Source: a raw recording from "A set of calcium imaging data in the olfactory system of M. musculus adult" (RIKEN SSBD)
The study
In vivo two-photon GCaMP imaging of sensory neurons, their axon terminals in glomeruli, and mitral/tufted cells in adult mice, comparing activity during nasal airflow and during odors at several dilutions.

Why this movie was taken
It is one trial of many, covering odors, dilutions and fields of view; nobody selected it for its content. A tracheotomized mouse received artificial sniffing (one cycle per 0.6 s, inferred) and a 12 s exposure to benzaldehyde 1:100 (name and dilution inferred from the file label). GCaMP3 is in mitral/tufted cells (dendrites in glomeruli, inferred); it brightens when calcium rises. Both panels show the same 441 x 24 µm strip, 0.66 µm per pixel. Top: gray fluorescence, lightly smoothed. Bottom: dF/F against the mean of 48-53 s, blurred; black no change, red to yellow to white increase, blue to cyan decrease. Frames are 0.102 s apart, each the mean of 3 scans, from 48.0 to 75.8 s of an 81 s recording. Stimulus times are not recorded; onset near 55 s is inferred from other sampled trials, so the end would be near 67 s. Motion and bleaching are uncorrected and detector offset is not subtracted.

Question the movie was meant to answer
Does fluorescence along the strip change around the odor exposure or with the sniff cycle, and if so where, when and in which direction?

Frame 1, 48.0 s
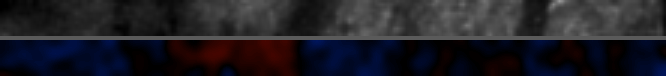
The strip crosses the glomerular layer of the olfactory bulb, where sensory axons carrying the same odorant receptor converge on a glomerulus and release glutamate onto the apical tufts of mitral and tufted cells. Those tufts, which here carry GCaMP3, make up the brighter, mottled domains. The darker gaps are probably borders with periglomerular cells and glia, or blood vessels, none of which would be labelled.

In this circuit, input normally arrives in bursts with each inhalation, because airflow delivers odor and can itself stimulate sensory neurons mechanically. Periglomerular and short-axon cells then restrain the tufts, so calcium can rise in one glomerulus and fall in another. The tracheotomy separates nasal airflow from breathing, so the imposed 0.6 s sniff sets the rhythm and benzaldehyde tests which glomeruli add an odor response to it.

The odor has probably not arrived, yet the tufts are not uniform. One stretch about 80 µm wide, the scale of a mouse glomerulus, sits modestly above its own baseline and stops sharply at a dark gap, while tufts on both sides are slightly below theirs. This suggests ongoing or sniff-driven activity confined to one glomerulus, but a single frame cannot separate that from slow drift or slight tissue movement.

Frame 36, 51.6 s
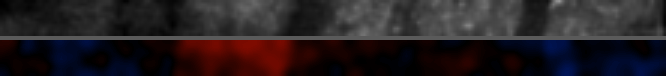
Mitral/tufted tufts in two glomeruli are driven by every artificial sniff, before benzaldehyde is expected. Calcium in the mottled glomerulus, the roughly 80 µm domain seen above baseline at 48.0 s, rises and falls every 0.6 s and has crested six times by 51.6 s, swinging between about 13% below and 10-18% above its own mean. The narrower glomerulus across the dark gap does the same, cresting slightly earlier, by about 0.1 s. Airflow probably excites the sensory axons of both, mechanically or through traces of odor in the air, with calcium falling again between inhalations. Such a regular rhythm does not fit slow drift or spontaneous events.

The dim tufts on the far side of the mottled glomerulus follow weakly and roughly in antiphase, so they probably receive later or earlier input, or are inhibited as their neighbour fires. The next glomerulus along, beyond the narrow one, and the tufts across the other gap show almost no sniff rhythm. Airflow alone therefore drives only some glomeruli, which also argues against movement of the whole tissue.

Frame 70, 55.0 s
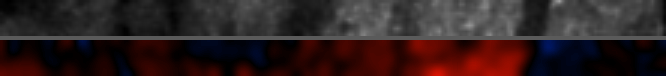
Calcium starts to rise in the mitral/tufted tufts of a new glomerulus at 55.0 s, close to the inferred benzaldehyde onset. This roughly 75 µm domain lies between the narrow glomerulus and the next dark gap. It had stayed within a few percent of baseline and barely followed the sniff, then gained about 15% across its width with a sharp edge at the gap. Such confinement fits sensory axons of one receptor type driving their own glomerulus, and the absence of earlier sniff activity makes a first odor response likely, though one sample cannot show that it lasts.

Until then airflow keeps its hold on the same two glomeruli. The mottled one crests every 0.6 s through 54.5 s and the narrow one about 0.1 s ahead of it, neither fading nor growing, so the slight rise of the narrow glomerulus at 55.0 s is its next expected sniff rather than an odor effect. Tufts beyond the dark gap brighten briefly around 54.6 s, out of step with the sniff, and are back at baseline by 55.0 s.

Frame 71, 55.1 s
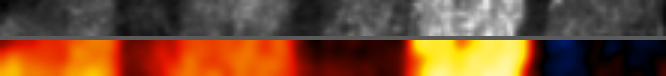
Within about 0.1 s, calcium surges in the mitral/tufted tufts of three glomeruli, probably the first strong response to benzaldehyde. The glomerulus that began rising at 55.0 s climbs furthest and brightens across its whole width. The dim tufts at the far end and the mottled domain, near baseline a frame earlier, now rise strongly too. The 55.0 s signal was therefore the leading edge of this response. The mottled glomerulus was due for its usual airflow-driven rise, but its gain of about 45% is already some three times its earlier crests, so odor adds to the sniff.

The response is selective: the narrow glomerulus between two responders barely changes, and tufts beyond the dark gap stay at or slightly below baseline, as they already were. Steady borders and unaffected neighbours argue against tissue movement. Benzaldehyde probably activates several receptor types, whose axons release glutamate together as odor-laden air arrives. Stronger or more sensitive input could explain the leader's head start. A change in airflow when the odor valve switches remains possible, and later sniffs must show whether the response persists.

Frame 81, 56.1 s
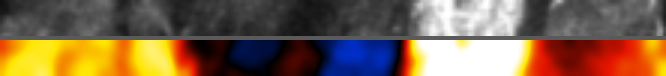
The shared benzaldehyde burst now splits into different time courses. The leading glomerulus and the far-end tufts peak at about 55.3-55.4 s, dip at 55.6 s and rise again by 55.8-55.9 s. That spacing is one sniff, so each inhalation drives another burst of glutamate from sensory axons.

The narrow glomerulus does join in at 55.2-55.3 s, so its earlier lack of response was partly delay. It then loses calcium without another burst and is below baseline by 55.8 s. The mottled domain also peaks at 55.2-55.3 s, shows at most a shoulder with the second sniff and is back near baseline by 56.1 s. Both glomeruli followed airflow before, so the odor has interrupted a response they normally give to every sniff. Periglomerular or short-axon cells recruited by the active glomeruli could suppress them. Loss of their own sensory input is as likely: in other work, suppressed mitral/tufted calcium was nearly always matched by less glutamate arriving (PMC8059884).

A small domain beside the far-end tufts, including labelled processes within what seemed a dark gap, follows another timing. It builds more slowly to 55.5 s, then jumps at 56.1 s while the leader is falling, so its sensory input probably arrives about 0.3 s later in the sniff. Tufts beyond the other gap begin to rise only after 55.3 s and stay weak.

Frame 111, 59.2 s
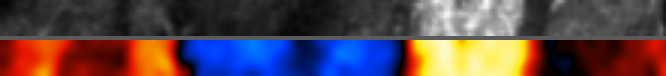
Benzaldehyde now drives a burst of calcium with every sniff, while two glomeruli settle into suppression. The leading glomerulus and the far-end tufts crest together every 0.6 s, and because calcium and GCaMP3 do not clear fully between bursts, the leader never comes near baseline. Its sniff-averaged level falls only slightly by 59.2 s. The far-end tufts lose roughly half of theirs, sniff by sniff and without a sudden step. Receptor adaptation or GABAergic inhibition of the sensory axon terminals could reduce their drive. The small domain fades more slowly and keeps bursting out of phase, rising as the leader falls. Tufts beyond the other gap also follow the sniff, cresting about 0.1 s after the leader, and weaken.

The narrow glomerulus loses its sniff rhythm altogether and settles about 26% below its pre-odor mean, deeper than the troughs it reached between sniffs before odor. It has therefore lost both its airflow response and some ongoing activity. The mottled glomerulus sinks below baseline by 56.7 s and nears the same depth by 59.2 s, but keeps a weak ripple timed with the leader rather than with its own earlier rhythm. The narrow glomerulus lies nearer the leader and shows no ripple, so spread light explains it poorly. Lateral inhibition or reduced sensory input would each fit.

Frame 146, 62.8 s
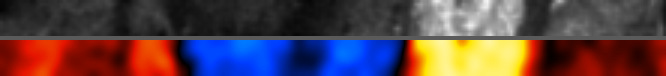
The benzaldehyde response has settled into a near-steady pattern, renewed by each sniff. Calcium in the leading glomerulus rises and falls every 0.6 s without missing a cycle, between roughly 90% and 147% above its pre-odor mean, and the far-end tufts swing with it at a lower level. Their earlier decline has nearly stopped, which probably reflects a balance between continuing odor input and adaptation plus inhibition. Each trough marks the pause between inhalations, when glutamate release from sensory axons wanes and calcium is extruded.

The small domain keeps bursting out of phase with the leader and slowly weakens, perhaps as its drive adapts. Tufts beyond the other gap are only slightly above their pre-odor mean but clearly sniff-locked, cresting about 0.1 s after the leader, so they too receive odor-linked input that airflow alone did not give them.

The narrow glomerulus stays about 26% below its mean with no sniff rhythm, and the mottled one averages about 20% below with a weak ripple. A level that holds so flat fits continuous loss of sniff-driven input at least as well as inhibition renewed on every inhalation, which would be expected to leave a rhythm of its own. Bleaching alone would not explain such unequal levels.

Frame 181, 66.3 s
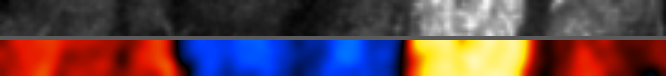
Benzaldehyde still holds the same pattern of excitation and suppression, with no sign that the odor has ended. The leading glomerulus and the far-end tufts burst together every 0.6 s with almost unchanged height, so sensory axons keep delivering glutamate on each inhalation with little further adaptation. The small domain bursts about 0.3-0.4 s after them. Opposite changes in the two groups at one moment therefore come from this steady phase offset, which a common brightness change could not produce.

The narrow glomerulus stays depressed and without rhythm. The mottled one remains at about 20% below its mean, with its weak ripple close to the leader's timing.

Tufts beyond the other gap gain calcium modestly: their sniff-locked bursts roughly double in average level around 63.6-64.8 s, peak at 64.4 s, then ease without returning to the earlier level. Weak late recruitment or partial release from inhibition is possible, as is slight focus drift, but the rise rides on bursts that continue at the same phase.

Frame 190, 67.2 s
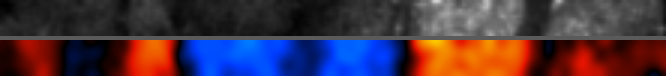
Benzaldehyde drive is probably ending: the mitral/tufted tufts show one more sniff burst and then miss the next. Calcium in the leading glomerulus and far-end tufts rises together from 66.5 s, crests at about 66.7 s, then falls. At 67.2 s, when another upstroke was due, the leader is much lower and still falling, and part of the far-end domain is at or slightly below baseline. After about twenty regular bursts, a missing one near the inferred odor end fits loss of glutamate release from sensory axons, though a delayed or weaker sniff remains possible.

The small domain fires once more, from 66.9 to a crest at 67.0-67.1 s. This is its usual lag of about a third of a second after the leader, so it is probably the late part of the same last odor sniff rather than drive that outlives the odor.

The mottled glomerulus shows its weak ripple with the leader's last burst and then sinks again, and the narrow one stays flat, so release of their suppression has not begun. Tufts beyond the other gap dip at 66.5 s and crest at about 66.8 s, a final sniff-locked burst of their own.

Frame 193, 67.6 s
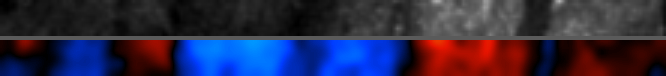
Excitation is now draining from the mitral/tufted tufts without renewal, which strengthens the case that benzaldehyde drive has stopped. Calcium in the leading glomerulus falls at every sample and no burst appears by 67.6 s, about 1 s after the last one began. A late sniff would have to be delayed by roughly 0.4 s, so it fits less well. A fall this smooth probably reflects calcium extrusion and GCaMP3 unbinding once glutamate release from the sensory axons wanes.

The small domain now loses most of its elevation, falling in the same way from its own burst at 67.1 s. The far-end tufts fall further, part of them below their pre-odor mean, and the depression in the mottled glomerulus beside the small domain deepens. Lingering inhibition could cause this undershoot, as could loss of the sniff-driven activity included in baseline. The weak ripple that lifted the mottled glomerulus during odor is also missing, which would lower its level. The narrow one barely changes, so neither is released yet. Because nearly every change is downward, a small focus shift may contribute.

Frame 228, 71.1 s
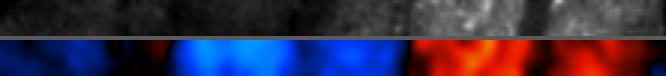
Sniff-timed bursts return to the leading glomerulus after about one missed cycle. Calcium in its mitral/tufted tufts bottoms near 67.8 s, rises weakly at 67.9 s, and from 68.6 s crests every 0.6 s at roughly 40-45% above the pre-odor mean, largest around 69.2-69.8 s. The bursts are far smaller than during odor but keep its timing, and this glomerulus barely followed the sniff before benzaldehyde. Odor lingering at low concentration in the nose or tubing is therefore the simplest reading. Lasting excitability, or airflow input freed from presynaptic inhibition, could also do it.

The far-end tufts pulse weakly in the same rhythm while staying below their pre-odor mean. The small domain pulses too, now in step with the leader rather than late, and fades towards baseline.

Tufts beyond the adjacent gap behave differently. From about 68.9 s they rise to 10-25% above baseline in irregular waves that no longer follow the sniff. The gap stays nearer baseline, so scattered light explains this poorly. Ongoing bursting inside that glomerulus is a guess.

The mottled and narrow glomeruli stay flat at their lowest levels with almost no sniff rhythm, so whatever removed their airflow response still holds.

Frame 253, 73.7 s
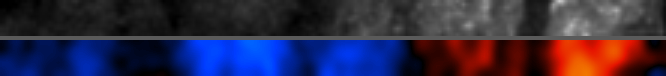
The leading glomerulus keeps bursting with every sniff while the airflow rhythm begins to return to the suppressed glomeruli. The leader's calcium crests at 71.5, 72.1, 72.7 and 73.3 s, a little lower each time until about 28% above its pre-odor mean, as expected if residual drive is fading. By 73.7 s it is in the trough before the next sniff.

The narrow glomerulus, flat for over 10 s, shows small rises about every 0.6 s that reach their largest at 73.6 s. The mottled one climbs slowly from its deepest level and has a first clear crest at 73.7 s. Both rise while the leader is low, and the narrow one slightly leads, close to their order and timing before odor. Airflow is therefore probably driving their sensory axons again as suppression lifts, although both remain well below their pre-odor means.

The neighbour across the gap does not share the sniff rhythm. Its calcium peaks at 71.9 s, dips at 72.3 s, then stays high from 72.7 to 73.7 s through two of the leader's bursts. Such slow, irregular waves suggest activity generated or prolonged within that glomerulus; the gap stays near baseline, which argues against scattered light.

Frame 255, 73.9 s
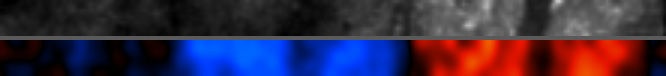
Sensory axons probably deliver another sniff-timed burst of glutamate to the leading glomerulus. Calcium in its mitral/tufted tufts rises slightly by 73.8 s, then strongly and across almost the whole domain by 73.9 s. That is 0.6 s after its last upstroke, and consecutive frames show the rise directly.

The neighbour beyond the gap loses some calcium meanwhile, coming off a plateau that had lasted about a second through earlier bursts of the leader. The opposite changes therefore coincide in this sniff without showing that the two are coupled in phase. With the gap near baseline, they do argue against a shared brightness or focus change; slight tissue movement may affect the gap edges.

The far-end tufts move from below baseline towards it, probably a weak version of the same burst. The narrow and mottled glomeruli sink as the leader rises, because their own crests, at 73.6 and 73.7 s, have just passed. Their airflow input probably reaches them earlier than the leader's residual drive, so this dip is the interval between two sniffs rather than a new suppression.

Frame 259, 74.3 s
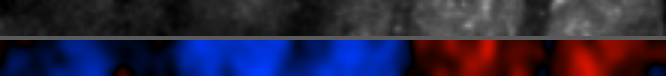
Calcium in the leading glomerulus now falls after its sniff burst, so one rise and fall has been followed frame by frame. Its mitral/tufted tufts crest at 73.9-74.0 s, then lose most of the gain by 74.3 s, about 0.6 s after the 73.7 s low. Glutamate release from sensory axons probably wanes between inhalations while calcium is extruded and GCaMP3 unbinds.

As the leader drains, the suppressed glomeruli rise in their turn. The narrow one gains a little at 74.1-74.2 s, and the mottled one, at its lowest at 74.1 s, loses about a third of its depression by 74.3 s. They keep the order they had before odor, narrow first and mottled about 0.1 s later, one sniff after their crests at 73.6-73.7 s. Their own airflow input arriving explains both steps more simply than a pause in inhibition.

The neighbour across the gap falls to about 74.2 s and stays low at 74.3 s, one sniff after it was high. Its activity does not repeat with the sniff, so its decline probably ends one of its slow waves. The far-end tufts sink below baseline with the leader.

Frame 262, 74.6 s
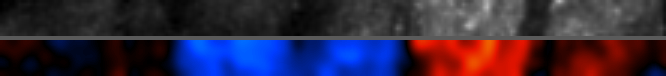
Each artificial sniff keeps delivering excitation to the leading glomerulus. Its mitral/tufted tufts stay low through 74.4 s, then gain calcium across the domain by 74.5 s and hold it at 74.6 s. That is 0.6 s after the last upstroke, so two successive cycles are now seen directly. Even at the trough the tufts remain about 10% above their pre-odor mean, and before odor they barely followed the sniff, so ordinary airflow alone does not explain the activity. Lingering benzaldehyde or lasting excitability is more likely; slow drift could raise the level but not make the rhythm.

The far-end tufts climb from below baseline to around it, which makes a weak burst with the leader more credible.

The mottled glomerulus crests at 74.4 s and then sinks through 74.6 s as the leader rises, and the narrow one drifts down after its smaller crest. These falls follow their own airflow-timed bursts. The mottled trough at 74.6 s is shallower than the one at 74.1 s, so its suppression is easing sniff by sniff. The neighbour across the gap stays low during this upstroke, between two of its waves.

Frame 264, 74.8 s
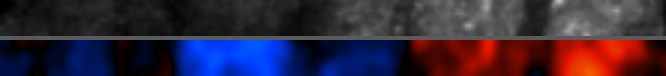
The narrow glomerulus now gives its clearest airflow-timed burst since the odor, so its suppression is lifting. It abruptly loses more than half of its depression between 74.6 and 74.8 s, one sniff after its smaller rise at 74.2 s and near the phase it held before benzaldehyde. Sensory axons are probably releasing glutamate onto these tufts again with each inhalation, although even this crest stays about 10% below the pre-odor mean. The mottled glomerulus, which normally follows by about 0.1 s, is only starting to rise at 74.8 s.

The leading glomerulus falls meanwhile, a little by 74.7 s and clearly by 74.8 s, as its own burst ends. Far-end tufts slip below baseline with it, as expected if they weakly follow its rhythm.

The neighbour across the gap regains calcium across most of its width in the same 0.2 s and becomes the most active domain. It had stayed low through the previous sniff, so this looks like another of its irregular waves rather than excitation passed on by the leader. The gap stays near baseline, so light spreading from either side does not explain it.

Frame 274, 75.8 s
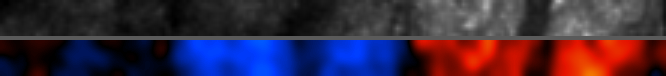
Airflow is again driving the suppressed glomeruli, each at its own point in the sniff. The narrow glomerulus sinks at 75.0-75.1 s, rises to about 75.3-75.4 s and falls again by 75.8 s. The mottled one crests at 74.9 s, bottoms at 75.3 s and crests higher at 75.5 s. Both rise while the leading glomerulus is falling or low, with the narrow one about 0.1 s ahead, close to their pre-odor order and timing. Returning sensory input explains this better than inhibition newly imposed on each sniff. Their crests are now about 10-15% below the pre-odor mean, the closest since the odor began to suppress them, but neither reaches it. Suppression has therefore outlasted the inferred odor end by about 9 s while slowly lifting.

Mitral/tufted tufts in the leading glomerulus crest near 75.1-75.2 s, fall to a low at 75.5 s and are rising again by 75.7 s, so residual drive still follows the 0.6 s rhythm. The far-end tufts move with it.

The neighbour across the gap dips slightly around 75.2 s, then stays high from 75.4 s to the end whatever the leader does. It shows no repeatable sniff phase.

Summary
Sensory axons deliver glutamate to mitral/tufted tufts in each glomerulus with every sniff, while local interneurons probably restrain the tufts. Before odor (48-55 s), airflow drove the mottled and narrow glomeruli every 0.6 s, the far-end tufts weakly, and the leading glomerulus hardly at all. At 55.0-55.1 s, near the inferred benzaldehyde onset, calcium surged in the leading glomerulus, the far-end tufts and the mottled glomerulus; the narrow one joined briefly at 55.2-55.3 s. Excitation then divided. The leading glomerulus burst with every sniff for 12 s, the far-end tufts did so at a declining then steady level, and a small domain burst about 0.3-0.4 s later in each sniff. The narrow glomerulus fell below baseline by 55.8 s and lost its rhythm; the mottled one followed by 56.7 s and kept only a weak ripple. After a last shared burst at 66.7 s, calcium drained until about 67.8 s, probably because the odor ended. The leading glomerulus then resumed small sniff-timed bursts to the end, while its neighbour across the gap showed irregular waves. From about 73 s the narrow and mottled glomeruli regained growing airflow-timed bursts, still below their pre-odor mean.

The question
Mostly answered. Fluorescence changes with both the odor and the sniff cycle. Odor raises it abruptly from 55.0 s in the leading glomerulus, far-end tufts and small domain, more weakly across the gap, and after a brief rise lowers it in the mottled and narrow glomeruli. The last odor-timed burst is at 66.7 s, which fits an exposure of about 12 s. Sniff modulation at 0.6 s is present before, during and after odor, but moves between glomeruli: the mottled and narrow before, the leading, far-end and small domains and the neighbour during, and the leading plus the recovering pair afterwards. Sharp borders, opposite signs and sniff timing argue against movement or bleaching as the main cause. Three repeat trials of this field show the same main pattern, with the mottled ripple and the late recovery varying in size. Stimulus times are unrecorded, and without an air control benzaldehyde cannot be separated from a valve-related airflow change.

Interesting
1. Benzaldehyde abolishes the airflow rhythm of the narrow glomerulus and nearly that of the mottled one, and holds both below their earlier troughs until about 6 s after the inferred odor end. Lost sensory input and lateral inhibition both fit; in other work suppressed mitral/tufted calcium was nearly always matched by reduced glutamate (PMC8059884). The suppression is clear, its cause is not. Imaging axon terminals or a glutamate sensor in these glomeruli, with local GABA receptor block, would separate the two.

2. Glomeruli burst at different sniff phases: narrow about 0.1 s before mottled under airflow, and the small domain 0.3-0.4 s after the leader under odor. I am confident of the offsets, which recur over many cycles and in repeat trials, but not of their use. Recording airflow and changing sniff frequency would test whether they follow fixed delay or phase.

3. Activity after odor takes two forms. The leading glomerulus keeps small bursts at the same phase as during odor, although it barely followed the sniff before, so lingering benzaldehyde is likely; in other work some glutamate signals also return slowly after odor (PMC8059884). The neighbour across the gap, sniff-locked during odor, then shows irregular waves without sniff timing, perhaps generated within the glomerulus. I have low confidence in either cause. A photoionization detector would time odor clearance, and stopping airflow at odor end would show which activity needs sensory input.

